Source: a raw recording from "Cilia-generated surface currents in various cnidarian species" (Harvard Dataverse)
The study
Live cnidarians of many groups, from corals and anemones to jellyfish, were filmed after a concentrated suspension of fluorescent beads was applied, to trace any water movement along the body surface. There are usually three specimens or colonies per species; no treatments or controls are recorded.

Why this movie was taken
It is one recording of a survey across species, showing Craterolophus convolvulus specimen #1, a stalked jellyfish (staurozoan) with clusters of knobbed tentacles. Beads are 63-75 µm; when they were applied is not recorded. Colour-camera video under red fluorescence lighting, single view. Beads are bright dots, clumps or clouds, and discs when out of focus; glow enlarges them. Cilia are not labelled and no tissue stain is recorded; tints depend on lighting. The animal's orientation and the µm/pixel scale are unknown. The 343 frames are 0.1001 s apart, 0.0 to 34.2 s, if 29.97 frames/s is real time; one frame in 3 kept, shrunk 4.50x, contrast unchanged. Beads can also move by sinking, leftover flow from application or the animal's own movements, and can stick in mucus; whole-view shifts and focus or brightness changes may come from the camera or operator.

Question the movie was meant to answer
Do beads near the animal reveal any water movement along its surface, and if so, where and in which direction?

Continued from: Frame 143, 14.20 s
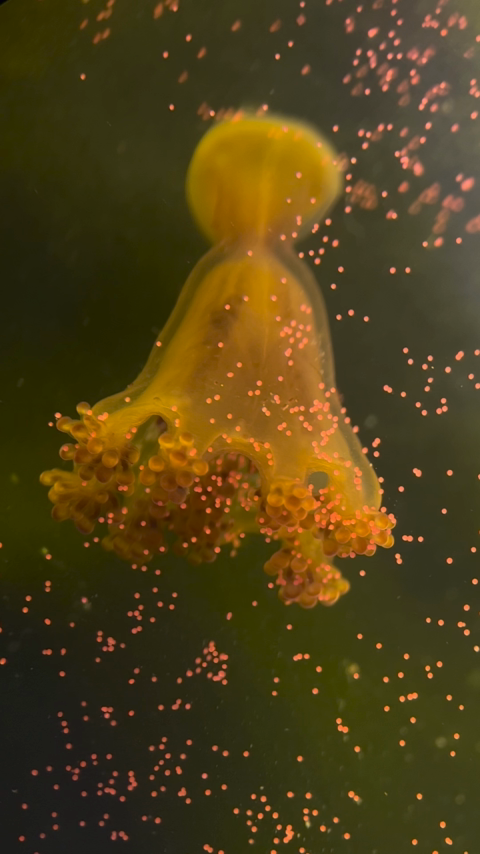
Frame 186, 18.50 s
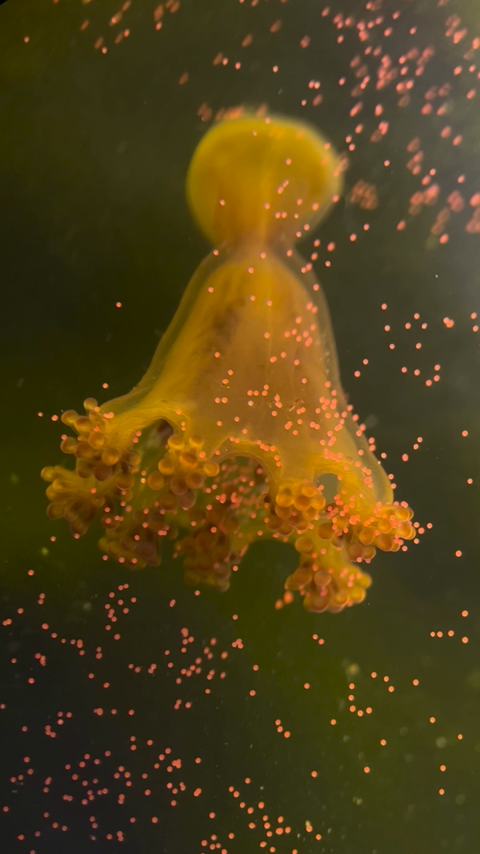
The stalked jellyfish keeps reopening, now slowly and unevenly: one flank of the calyx rim swings outward, its lowest cluster follows, and an inner cluster lengthens, so clear water shows between them by 18.50 s. The opposite flank and the peduncle barely move, which rules out a camera shift. The spreading slows toward the end, as expected if muscle tone is fading and springy mesoglea is nearing its resting shape.

Beads over the spreading knobs seem to travel outward with them, while those in open water beyond the arms drift the other way and slow down. That contrast suggests some are caught on tentacle surfaces, though individual beads are hard to follow. A blurred clump, probably deeper, stays put as the lowest cluster moves off it, so it is not attached to those knobs.

Beads beside the calyx drift toward the peduncle's level, but well off the epidermis. This coordinated, slowing motion still suits leftover circulation better than cilia.

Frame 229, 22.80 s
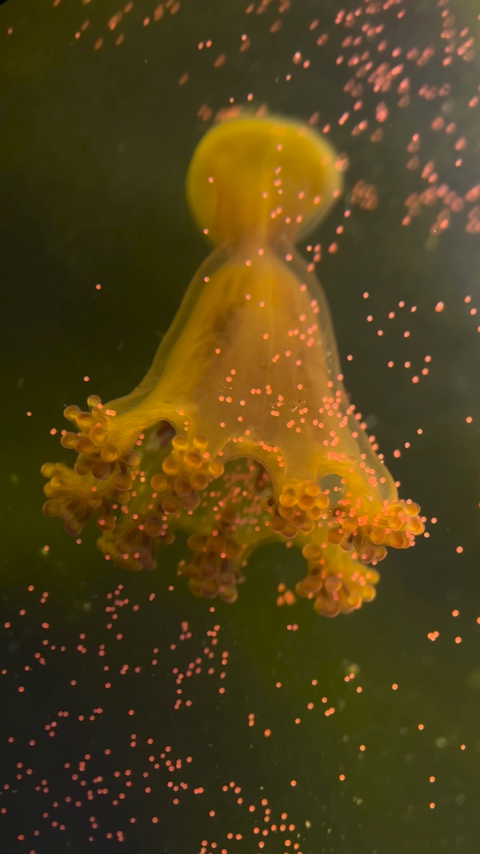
The stalked jellyfish is still relaxing, slowly and mainly on one side. Its lowest cluster and the outer cluster beside it move gradually farther outward, and a darker inner cluster lengthens. The peduncle and opposite arms hold nearly still. Probably muscle tone is still fading and the mesoglea is springing back; no arm folds toward the mouth.

At least one bead on the lowest cluster travels outward with its knobs, while nearby free beads drift the opposite way. This strengthens the case for adhesion to the tentacles, probably by mucus or perhaps by discharged stinging cells. The blurred clump beside it stays put, so it remains unattached.

Beads beside the calyx drift in the same sideways, peduncle-ward direction: toward the wall on one flank but away from it on the other. Cilia would be expected to carry beads along each flank, so this looks like leftover circulation. Beads over the calyx move less, perhaps because some are stuck; slow ciliary flow there remains unproven.

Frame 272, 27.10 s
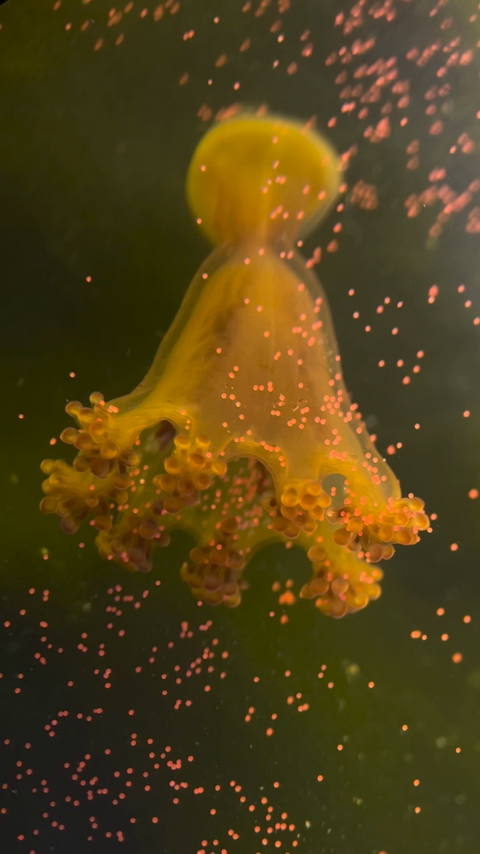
The stalked jellyfish is close to its resting feeding posture: relaxation has become a very slow, slight spread, almost all on the flank that lagged. Its outer knobs edge outward and the lowest cluster lengthens a little, while the other flank and the peduncle stay nearly still. Residual muscle tone is probably fading as the elastic mesoglea recovers, and no arm brings beads toward the mouth.

Beads over the body differ from one another. Those on the lower calyx, beside the fixed grains, barely move relative to the tissue and are probably held in mucus. Most beads over the mid calyx creep peduncle-ward by roughly half a bead diameter in 4.3 s, although the wall beneath does not shift that way. Two over the peduncle's flank drift faster, with the water beside it. The mid-calyx creep could be slow surface transport by cilia, or beads sliding or hovering in weak circulation. Two beads that started side by side beneath the blurred clump separate, the sharper one moving faster, which suggests that flow differs with depth.

Beads on opposite sides of the calyx still drift the same sideways way, while many beyond the arms are nearly still. That favours weak leftover circulation beside the animal; over the mid calyx, cilia cannot be excluded.

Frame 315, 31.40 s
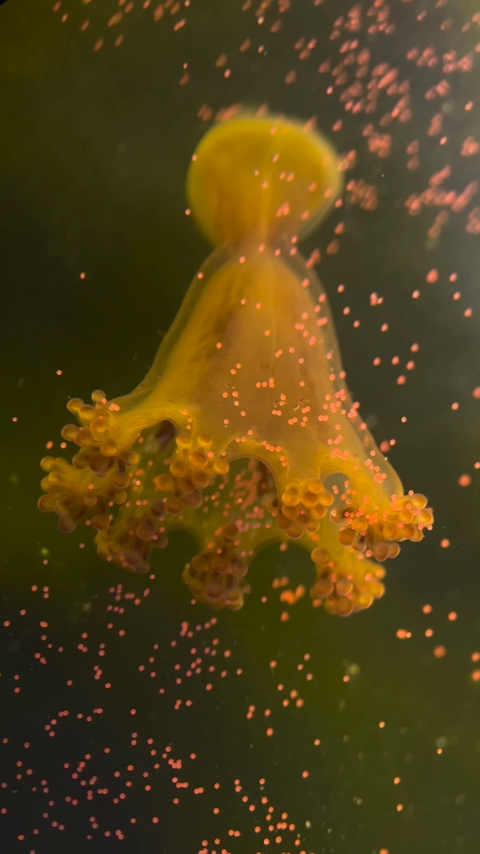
The stalked jellyfish is nearly at rest, with only a trace of relaxation left. The outer knobs of one flank still edge outward, while the other flank, the peduncle and the bays between the arms barely change, which fits muscle tone fading to a low level. No arm folds toward the mouth, so there is still no visible feeding response to the beads.

Most beads over the lower calyx keep their places beside the fixed grains, supporting retention, probably in mucus. Most over the mid calyx keep their spacing but creep together peduncle-ward, by about half a bead diameter in 4.3 s, while the wall beneath holds still. This creep has hardly slowed, so it could be surface transport, but beads over the peduncle and in the water beside the calyx share the peduncle-ward component, so slow circulation could carry all of them.

On one flank, beads drift toward the calyx, and the same sideways motion continues well beyond the arms; at the far edge of the peduncle others drift off its outline. Beads beside the calyx grow blurrier, probably sinking out of focus. A loose trio there closes into a tight group because its members move unequally, perhaps from depth differences. Circulation explains the open-water motion better than cilia; the calyx creep is undecided.

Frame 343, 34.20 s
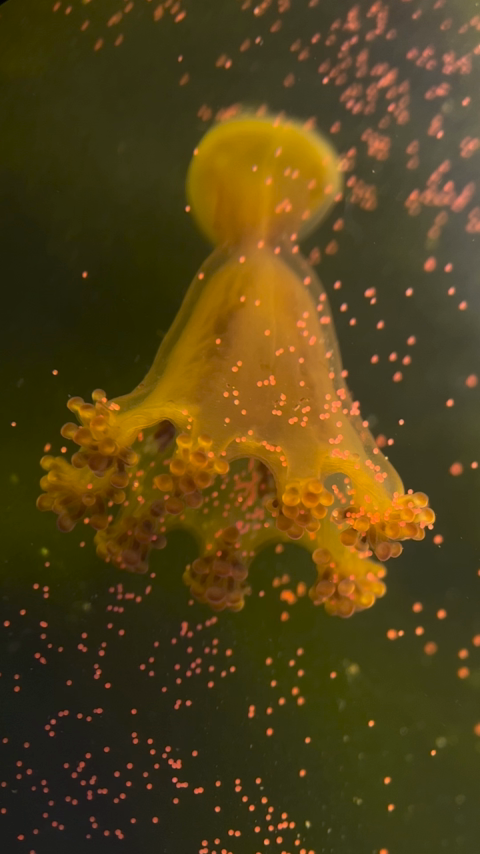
The stalked jellyfish ends the movie open and almost at rest, having recovered from its contractions. Its outermost knobs edge out by only a trace, mainly on one flank, while the neck, peduncle and bays between the arms hold still, so residual muscle tone is probably almost gone. No arm is seen carrying beads to the mouth.

Most beads over the lower calyx, and those among the knobs of the most bead-laden arm cluster, stay with the tissue. They are probably held in mucus, which would also prevent them from reporting ciliary flow. Beads over the mid calyx still creep peduncle-ward, by only about a quarter of a bead diameter in 2.8 s. Free beads beyond that arm cluster still drift sideways toward the animal's midline, including some well below the arms, while those beside the upper calyx and over the peduncle also move peduncle-ward. On the other flank, a bead near the arms moves away from the body, whereas dense groups farther off barely move.

The sideways drift does not follow the epidermis, so circulation remains likelier than cilia there. The slow mid-calyx creep is the one motion directed along the surface, but open-water beads share its direction. The movie therefore shows no clear current made by the animal and cannot exclude a slow or very thin one.

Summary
Craterolophus is a muscular, elastic cup. Longitudinal muscle serves each arm, and a ring muscle split into eight sections narrows the rim between them (PMC5088631); relaxation plus recoil of the mesoglea probably reopens it. The animal began open, with knobbed tentacles spread for feeding (0-3.6 s). An operator's tool, most likely a pipette, then released beads in repeated pushes (3.7, 4.6, 5.0 and 5.4 s) that drove them outward in streaks and rippled the surface.

About 0.3 s after the first beads, one flank folded its arms under a bulging rim (4.0-4.2 s). The other flank, still extended at 4.1 s, was folded by 5.5 s. After a partial spread, a second contraction snapped in the remaining low arms (6.9-7.3 s), each within about 0.2 s, while the peduncle barely changed. The arms lengthened again from about 8 s, quickly at first and then ever more slowly. By 34.2 s the bays were open again, though one flank remained slightly less spread than at the start. No arm visibly carried beads to the mouth.

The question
Partly answered. Beads reveal water movement near the animal, but none can be firmly assigned to its surface. From 3.7 to 5.6 s they stream away from the pipette in many directions, cross the body outline, and briefly circle in an eddy beside the arms. From 9.9 to 34.2 s, free beads beside the calyx drift sideways and toward the peduncle's level, in the same direction on both sides, so toward the wall on one flank and away from it on the other. Leftover circulation explains this best. Beads on the lower calyx stay with the tissue. Beads over the mid calyx creep toward the peduncle at roughly one bead diameter in 8 to 10 s (22.8-34.2 s) while the wall stays still. This is the best candidate for a surface current, but beads over the peduncle and beside the calyx share the direction, so circulation, or sinking seen at an angle, could also cause it.

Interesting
1. The arms fold at different times, then recover over more than 25 s, unevenly between flanks. This suggests that arms or sectors are controlled partly independently, which their separate muscles would allow. The first contraction follows bead delivery closely; water jolt and bead contact are not separated. The second comes about 1.5 s after the last push and could be spontaneous. Touching single arms, and comparing bead-free water pulses with gentle bead addition and undisturbed animals, would test this.

2. Beads keep their places over the lower calyx, and at least one moves outward with tentacle knobs, while mid-calyx beads creep. Mucus or discharged stinging cells may hold the first kind; the creep could be ciliary. Adhesion to the knobs is fairly likely; the rest is a guess. Side-view focusing, longer filming after the water settles, and dead-animal controls would help.

3. Arms fold inward quickly and in groups, then reopen, with no visible sign of one arm delivering beads to the mouth. This looks more protective than feeding, so feeding may need chemical cues. My confidence is low: the movie is short, the mouth is hidden, and beads visible in the bay between the arms at 34.2 s could lie inside the cup or in front of it. Offering plain and prey-extract-coated beads, with a view into the mouth, would test this.

